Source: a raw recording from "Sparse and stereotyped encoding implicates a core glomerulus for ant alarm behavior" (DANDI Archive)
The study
The authors image odour-evoked calcium responses in the antennal lobe, the brain's first smell centre, of living clonal raider ants (Ooceraea biroi). They give alarm pheromones, general odorants or paraffin oil (negative control), to ask how alarm pheromones are represented across glomeruli and how alike this is between individuals.

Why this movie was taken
It is one of many recordings across ants, odours and concentrations, not chosen for what it shows. The ant is a worker 98-104 days into adulthood, with GCaMP6s in olfactory sensory neurons; their axons end in glomeruli, which brighten as calcium rises. 6-methyl-5-hepten-2-one (0.75%), an alarm pheromone, is given from 2.3 to 7.3 s. Two-photon imaging of the right antennal lobe; up is lateral, right is anterior, but the picture may be rotated or mirrored. Left: fluorescence, dim planes brightened. Right: rise over the first two volumes, black 0% or less, white +150%; falls are not shown, and movement or depth drift can cause speckle, patches or bright edges. Both are maximum projections of 8 planes (35-140 µm deep, 15 µm apart), so depth is lost. Sideways movement was cancelled; bleaching was not corrected. 40 frames, about 1.2 s apart, 0 to 47.18 s; 0.385 µm per pixel.

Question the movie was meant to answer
Does calcium in the antennal lobe change around the odour exposure, and if so where, when and for how long?

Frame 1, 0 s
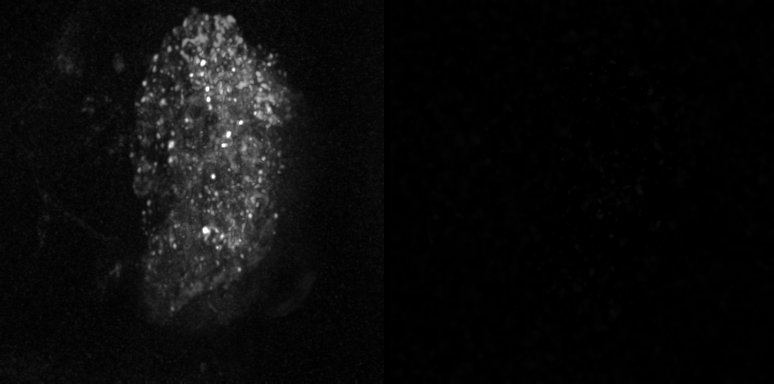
This is the antennal lobe of a living worker ant, where olfactory sensory neurons from the antenna deliver their first signals to the brain. In insects generally, each neuron expresses mainly one odorant receptor together with the co-receptor Orco, and neurons sharing a receptor send their axons to the same glomerulus. There they synapse onto projection neurons, which carry the signal to higher centres, and onto local interneurons. The clonal raider ant has about 500 glomeruli, so an odour can be encoded by which of them become active. When a receptor binds its odorant, the neuron fires, calcium enters its axon terminals and GCaMP6s brightens; the signal here therefore reports sensory input, not the lobe's output.

The experiment asks which terminals respond to the ketone 6-methyl-5-hepten-2-one, due at 2.3 s, and for how long.

The lobe is now at rest before odour. Resting GCaMP6s fluorescence outlines the packed axonal neuropil, with faint rounded glomerular territories and many bright puncta, which are probably dense axon swellings or clumped indicator rather than active glomeruli. The rise map is almost empty, as expected since this volume is part of its own baseline, so it cannot rule out steady spontaneous firing.

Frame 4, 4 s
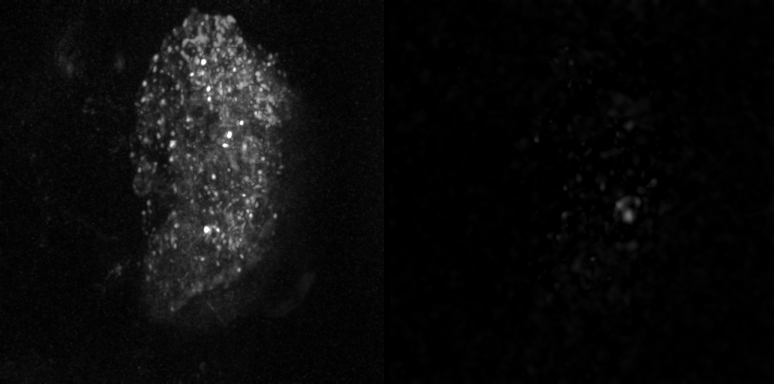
Olfactory sensory neurons feeding a small part of the lobe have begun to respond to the ketone. Calcium rises in one compact patch about 6 by 11 µm, the size of a small glomerulus, midway along the lobe and toward its anterior side if the stated orientation holds. The patch is faint at about 2.4 s, just as odour delivery begins, and clearly stronger by 3.6 s, when its core is nearly half as bright again as at rest. Its arc and separate bright core may be axon terminals packed unevenly within one glomerulus, or two small neighbours overlapping in the projection.

This onset fits receptor-driven firing that opens calcium channels in the terminals, with calcium and GCaMP6s signal building over a second or so. Drift is a less likely cause, because it should not favour a single patch. A weaker, diffuse rise farther lateral is only a candidate. The scattered specks are probably noise or slight movement, and most of the lobe stays quiet, so the response so far is sparse.

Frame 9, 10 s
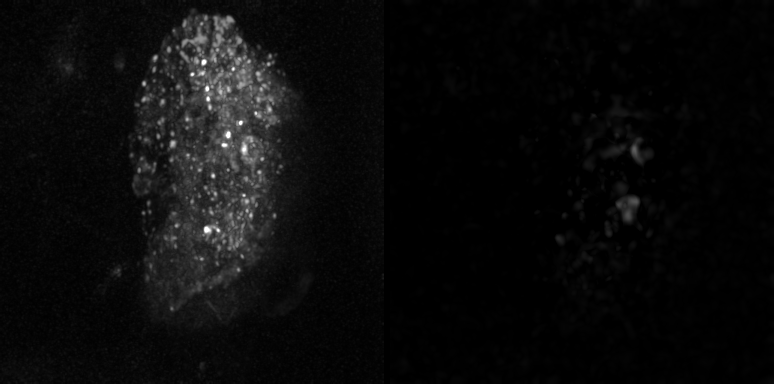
The first glomerular territory keeps its calcium high throughout the ketone exposure, easing only a little between 5 and 7 s, so its sensory input is sustained rather than a brief burst at onset. At 8-10 s, after the nominal odour end, its arc and core merge into a fuller patch. Meanwhile a second glomerulus is recruited about 22 µm more lateral. The posterior part of its rim brightens slightly by about 5 s, while odour is still arriving, and becomes a crescent nearly 1.8 times its resting fluorescence by 10 s. A faint band just posterior to it at 7 s is a separate structure, perhaps a neighbouring axon bundle.

The first site's late growth probably reflects odour lingering around the antenna, plus slow GCaMP6s decay holding earlier signal. An onset during exposure speaks against a pure off-response at the second site; its slow climb may mean receptors that need longer exposure. A crescent can be a displaced edge, but bright puncta a few micrometres away change by less than a tenth, so real calcium entry is more likely. A posterior-medial spot peaks at 8 s and weakens, so it remains doubtful, as does the earlier diffuse lateral candidate. Most of the lobe remains quiet.

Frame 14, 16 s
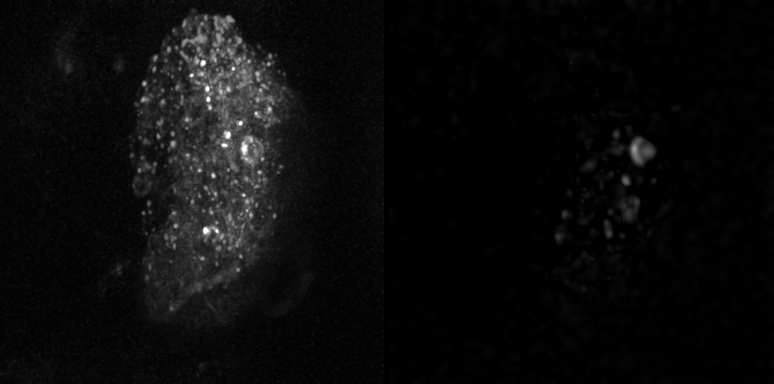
The two glomerular territories now part ways. Calcium in the first responder falls gradually from about 11 s but is still above baseline at 16 s, while the lateral site fills from a crescent into a rounded patch about 11 µm across and becomes the strongest signal. Its resting-scale fluorescence also brightens as a ring, consistent with terminals concentrated around a glomerular rim; the posterior rim has doubled since before odour.

The first site's slow fall, longer than GCaMP6s decay alone would usually give, suggests weakening input from residual odour, perhaps with receptor adaptation or presynaptic inhibition. The lateral site's rise nearly 9 s after nominal odour end weakens my idea that its receptors simply need longer exposure, since they should fade first as odour clears. Because its climb began during exposure, a slow response that outlasts the odour fits better than an off-response; spontaneous firing remains possible. Depth drift is a poorer explanation for this glomerulus, since its neighbouring puncta hold steady while its rim doubles. Drift does better for the small puncta-like rises that accumulate posteriorly and medially from 13 s.

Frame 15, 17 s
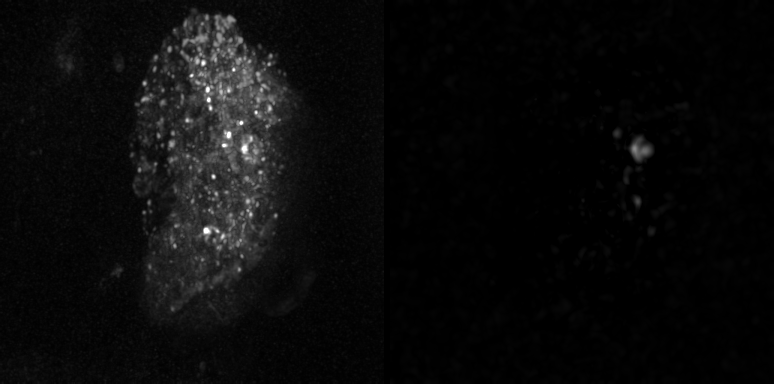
Much of the lobe's late signal disappears within one volume, which looks more like the brain shifting back in depth than olfactory sensory neurons falling silent. The scattered posterior and medial puncta are almost all gone by 17 s, together with most of the first responder's patch, leaving only small spots near it. Calcium clearance and GCaMP6s decay could dim one glomerulus this quickly after slow waning, but unrelated sites would not be expected to drop together. The tissue now resembles its pre-odour state more closely than at 16 s, so the first responder's near-baseline reading is the more trustworthy one: its odour input has probably ended or nearly so, and displacement may have prolonged its apparent tail.

The lateral site persists nearly 10 s after nominal odour end. Its patch is slightly dimmer and becomes an arc with a core, as if a slightly different depth were sampled, but the bright posterior part of its rim keeps its doubled fluorescence across the shift. A signal that survives when the drift-like specks vanish is probably raised calcium rather than displacement.

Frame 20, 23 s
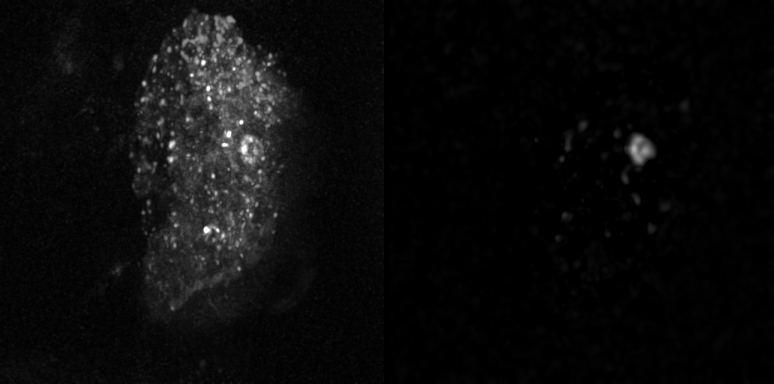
The lateral glomerulus keeps a raised calcium signal to 23 s, almost 16 s after nominal odour end, while the first responder stays near baseline apart from small remnants. GCaMP6s decay, a few seconds at most, cannot hold a signal this long, so its sensory neurons are probably still firing, either as a response that outlasts the odour or through a spontaneous change in rate. In fruit flies, about a quarter of sensory-axon responses outlast a 10 s odour, though most responses return to baseline within the 20 s recorded (PMC5960692), so a signal still growing now is unusual.

The glomerulus in fact strengthens, from about 50% above rest at 17 s to about 75% at 23 s, past its level at 16 s, and its rim closes again into a ring by 19 s. The bright puncta beside it hold steady, which favours real calcium. Faint specks returning on the posterior side show that some displacement continues, so ketone-driven firing is not established.

The ring and some specks have come back but the first responder's patch has not, which supports a true end of its odour input.

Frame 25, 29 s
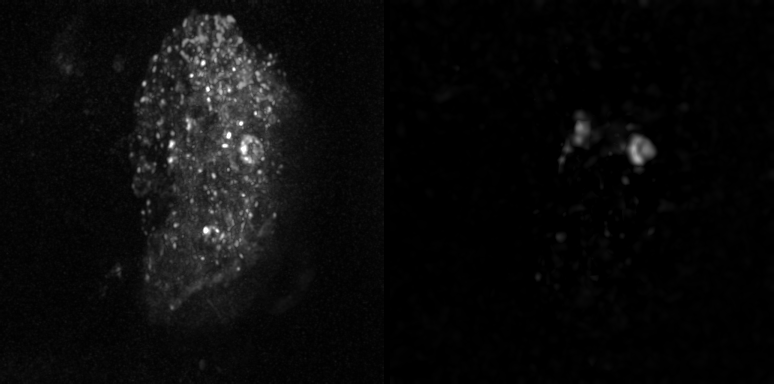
A new posterior territory brightens about 20 s after nominal odour end, probably through a bout of olfactory sensory neuron firing, spontaneous or very delayed, rather than a direct ketone response. It lies roughly 24 µm from the lateral glomerulus, appears at 28 s and reaches about 60-70% above rest by 29 s as an uneven patch with a beaded tail, while a faint haze spreads between the two sites. The beads could be active axon swellings. Specks already lay there at 23 s, faded by 25 s and returned with others elsewhere, as tissue moving in depth would produce. But the lobe's other structure hardly changes as the patch grows, and no other territory makes a comparable jump, so real calcium entry is more likely. The same territory rises briefly at about 25-28 s in another recording from this ant, at 12% ketone, which shows that it can become active late but not why.

The lateral glomerulus stays raised and keeps its ring to 29 s. Its patch narrows at 24-25 s and refills by 27 s, roughly in step with the specks, so that wobble is probably movement. The first responder shows no renewed patch, consistent with its odour input having ended.

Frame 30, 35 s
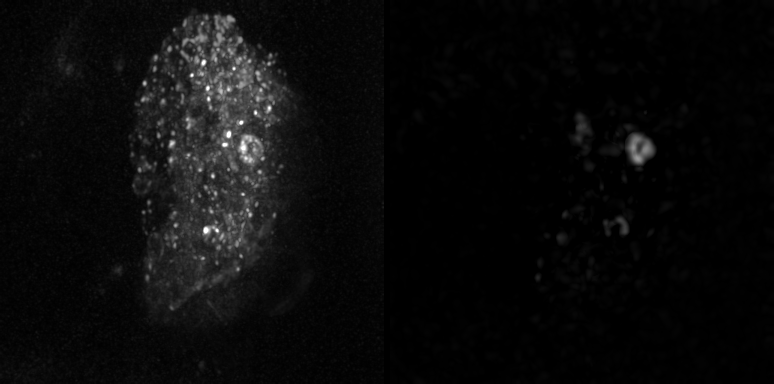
Sensory input to the two late sites now separates. The posterior territory loses its beaded tail by about 31 s and its patch fades unevenly to roughly half its peak rise at 35 s, while the lateral glomerulus stays raised, its arc and core closing into a ring. A bout of olfactory sensory neuron firing that switched on within a few seconds and now winds down slowly would explain the posterior course; slow local movement in depth fits a quick rise and gradual fall less well.

The lateral signal, 28 s after the nominal odour end, probably reflects ongoing firing, since GCaMP6s decay is far too short and steady neighbouring puncta make a lasting positional offset less likely.

At 35 s, a faint arch appears about 6 µm medial to the first responder's centre, so it overlaps that territory's edge rather than repeating its early arc. Activity in a neighbour or in a few of the same axons is possible, but medial specks also strengthen, so displacement is equally plausible. One volume cannot decide, and a direct ketone response is unlikely this late.

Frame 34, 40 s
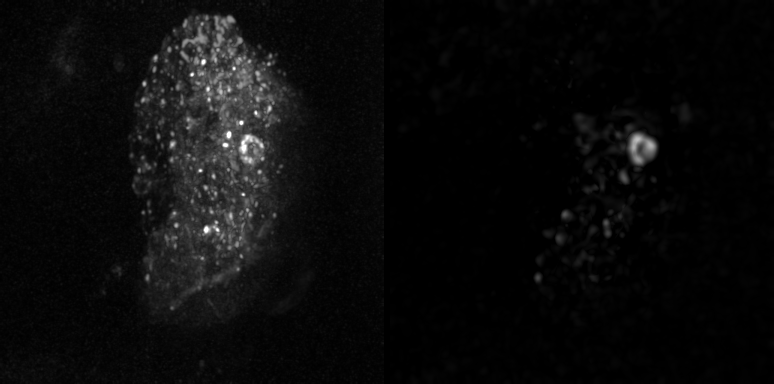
Olfactory sensory neurons feeding the lateral glomerulus still appear to hold raised calcium, nearly 33 s after the nominal odour end, while no other territory shows convincing new input. Its signal is a near-complete ring around a dimmer core at 40 s, matching the beaded ring in resting-scale fluorescence. In honeybees and some other insects, sensory axons end mainly in a glomerulus's outer layer, and a similar arrangement here could explain the hollow centre. Tonic firing remains plausible, but the slight brightening at 40 s coincides with more specks across the posterior and medial lobe, so some of it is probably displacement.

The arch near the first responder fades by 36 s, becomes a faint broken ring at 38 s and then separate dots. This weakens the case for reactivation of those axons and fits terminals or swellings shifting through the imaged planes. The posterior remnant stays weak, and a faint band and small spot beside the lateral glomerulus are equally uncertain.

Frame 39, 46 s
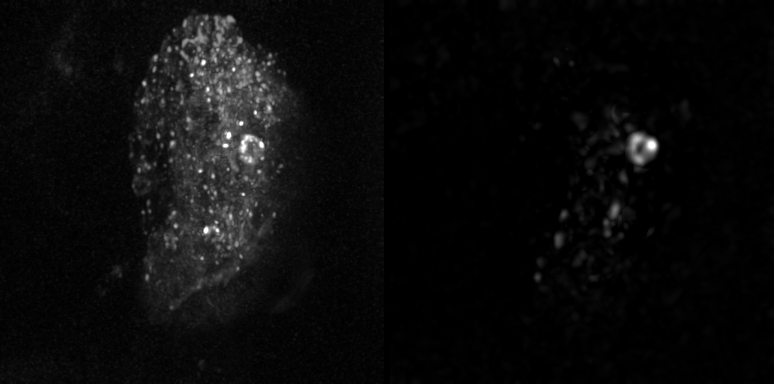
Part of the lateral glomerulus's axonal rim brightens over a few seconds, while the rest of its ring stays raised almost 39 s after the nominal odour end. A compact spot on the anterior side, about 5 µm across, strengthens at 41-42 s and holds to 46 s with a slight decline. Olfactory sensory neurons sharing a receptor usually fire together, so a whole-glomerulus response should lift the rim more evenly; instead the opposite, posterior rim slips a little. The spot is therefore probably a few terminals or one dense swelling gaining calcium, or bright material moving into an imaged plane. The bright spot at 17 s lay on the posterior rim, so it is no precedent for this one. Bright puncta just outside the glomerulus hold steady, but specks are at their most widespread, so neither reading can be excluded.

Close to the first responder, about 5 µm posterior to its centre, a small elongated patch with separate dots appears by 44 s and persists to 46 s. Spontaneous firing could reactivate some axons there, but the territory does not refill and specks strengthen elsewhere, so this is not a convincing second response. The early patch remains the input most sharply timed to the odour.

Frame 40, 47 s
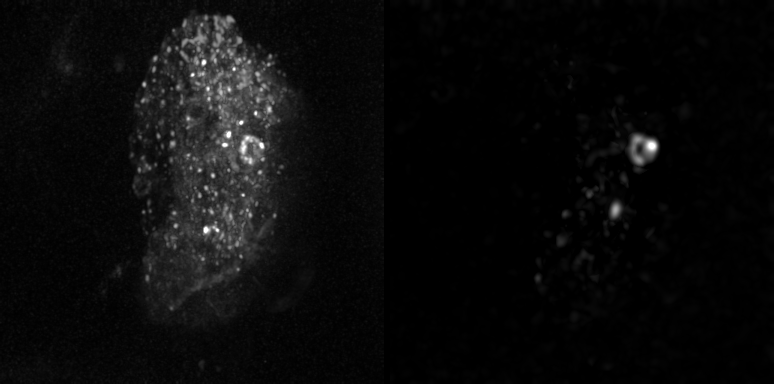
Olfactory sensory neurons feeding the lateral glomerulus end the recording with calcium apparently still raised, almost 40 s after the nominal odour end. The rim dims slightly by 47 s while its anterior bright spot holds, so the two vary partly independently, as expected if the spot is a few terminals or one swelling rather than the whole glomerulus.

Close to the first responder, the elongated patch brightens and becomes more compact as its neighbouring dots and most specks across the lobe fade. That opposite change makes local calcium entry somewhat more plausible than I allowed at 46 s. Yet the patch is only about 5 by 8 µm, smaller than the original response, so a single dense swelling better centred in an imaged plane would look similar.

Overall, the ketone probably drove one small territory from onset until some seconds after delivery. The lateral glomerulus began to rise during delivery, climbed slowly and never returned to baseline. The same glomerulus follows this course in two other ketone recordings from this ant, at 0.75% and 12%, so chance spontaneous firing or displacement is now unlikely. A slow, persistent ketone response is the best reading, although without a paraffin-oil recording a reaction to the airflow or to imaging itself remains possible.

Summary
Olfactory sensory neurons carry odour information from the antenna to glomeruli in the antennal lobe. When they fire, calcium enters their axon terminals and GCaMP6s brightens, so this movie reports sensory input rather than lobe output. The lobe was quiet at 0 s. As the ketone arrived, one small glomerulus-sized territory midway along the lobe began to respond, faintly at 2.4 s and clearly by 3.6 s. Its calcium stayed high through delivery, filled out at 8-10 s, waned from about 11 s and was near baseline by 17 s. Residual odour and GCaMP6s decay could explain the tail. A second glomerulus, roughly 23 µm more lateral, began to brighten along its rim at about 5 s, during delivery, was a crescent by 10 s, strong by 16 s and nearly twice its resting fluorescence by 40 s; it never recovered, ending as a ring with a bright anterior spot at 47 s. Scattered puncta came and went, notably dropping together at 17 s, so some depth movement is likely, but the lateral glomerulus kept its signal through that drop. A posterior territory rose by about 60-70% at 28-30 s and then faded slowly, probably a late bout of firing unrelated to odour onset.

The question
Yes for where and when; only partly for cause. Calcium changes in very little of the lobe. One central territory rises with delivery (2.4-3.6 s), stays raised beyond its end at 7.3 s, and is nearly gone by 17 s; this is probably a direct ketone response, although it is not clearly repeated in this ant's other recordings, where movement is larger. The lateral glomerulus starts to rise at about 5 s, is strong at 16 and 23 s, and is still raised at 40 and 47 s. The same glomerulus rises from about 7-9 s and stays raised in two other ketone recordings from this ant, and a site in the same part of the lobe does so in two other ants, so a slow, persistent response is much more likely than chance firing or displacement. Its similar timing and size at 0.75% and 12% leave open a response to airflow or to imaging itself. With a two-volume baseline, no paraffin-oil comparison and falls hidden, the movie cannot prove odour specificity, exclude inhibition or fix the first response's exact end.

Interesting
1. The lateral glomerulus stays raised for almost 40 s after odour, far longer than GCaMP6s decay. In fruit flies most sensory-axon responses return to baseline within a 20 s recording (PMC5960692), so this is unusually long. Steady puncta beside it and its repetition across recordings favour real, sustained calcium, with moderate to high confidence; that the ketone causes it is moderately likely. Paraffin-oil and no-odour trials with a longer baseline and a calcium-independent red marker would test this.

2. Its signal is a ring around a dimmer core at 40 and 47 s. Sensory terminals may occupy mainly the glomerular rim, as in honeybees. The ring is clear, but its anatomical meaning is only moderately likely. High-resolution stacks with sensory axons and projection neurons labelled separately would test it.

3. The anterior rim spot strengthens from about 40 s without the whole ring following. This could mean control of calcium in individual terminals, or a dense swelling moving into a plane; confidence is low. The late central patch at 47 s is similarly compact and lies about 5 µm posterior to the first responder's centre, so it may belong to a neighbour. Fast single-plane imaging with a red reference could separate these explanations.

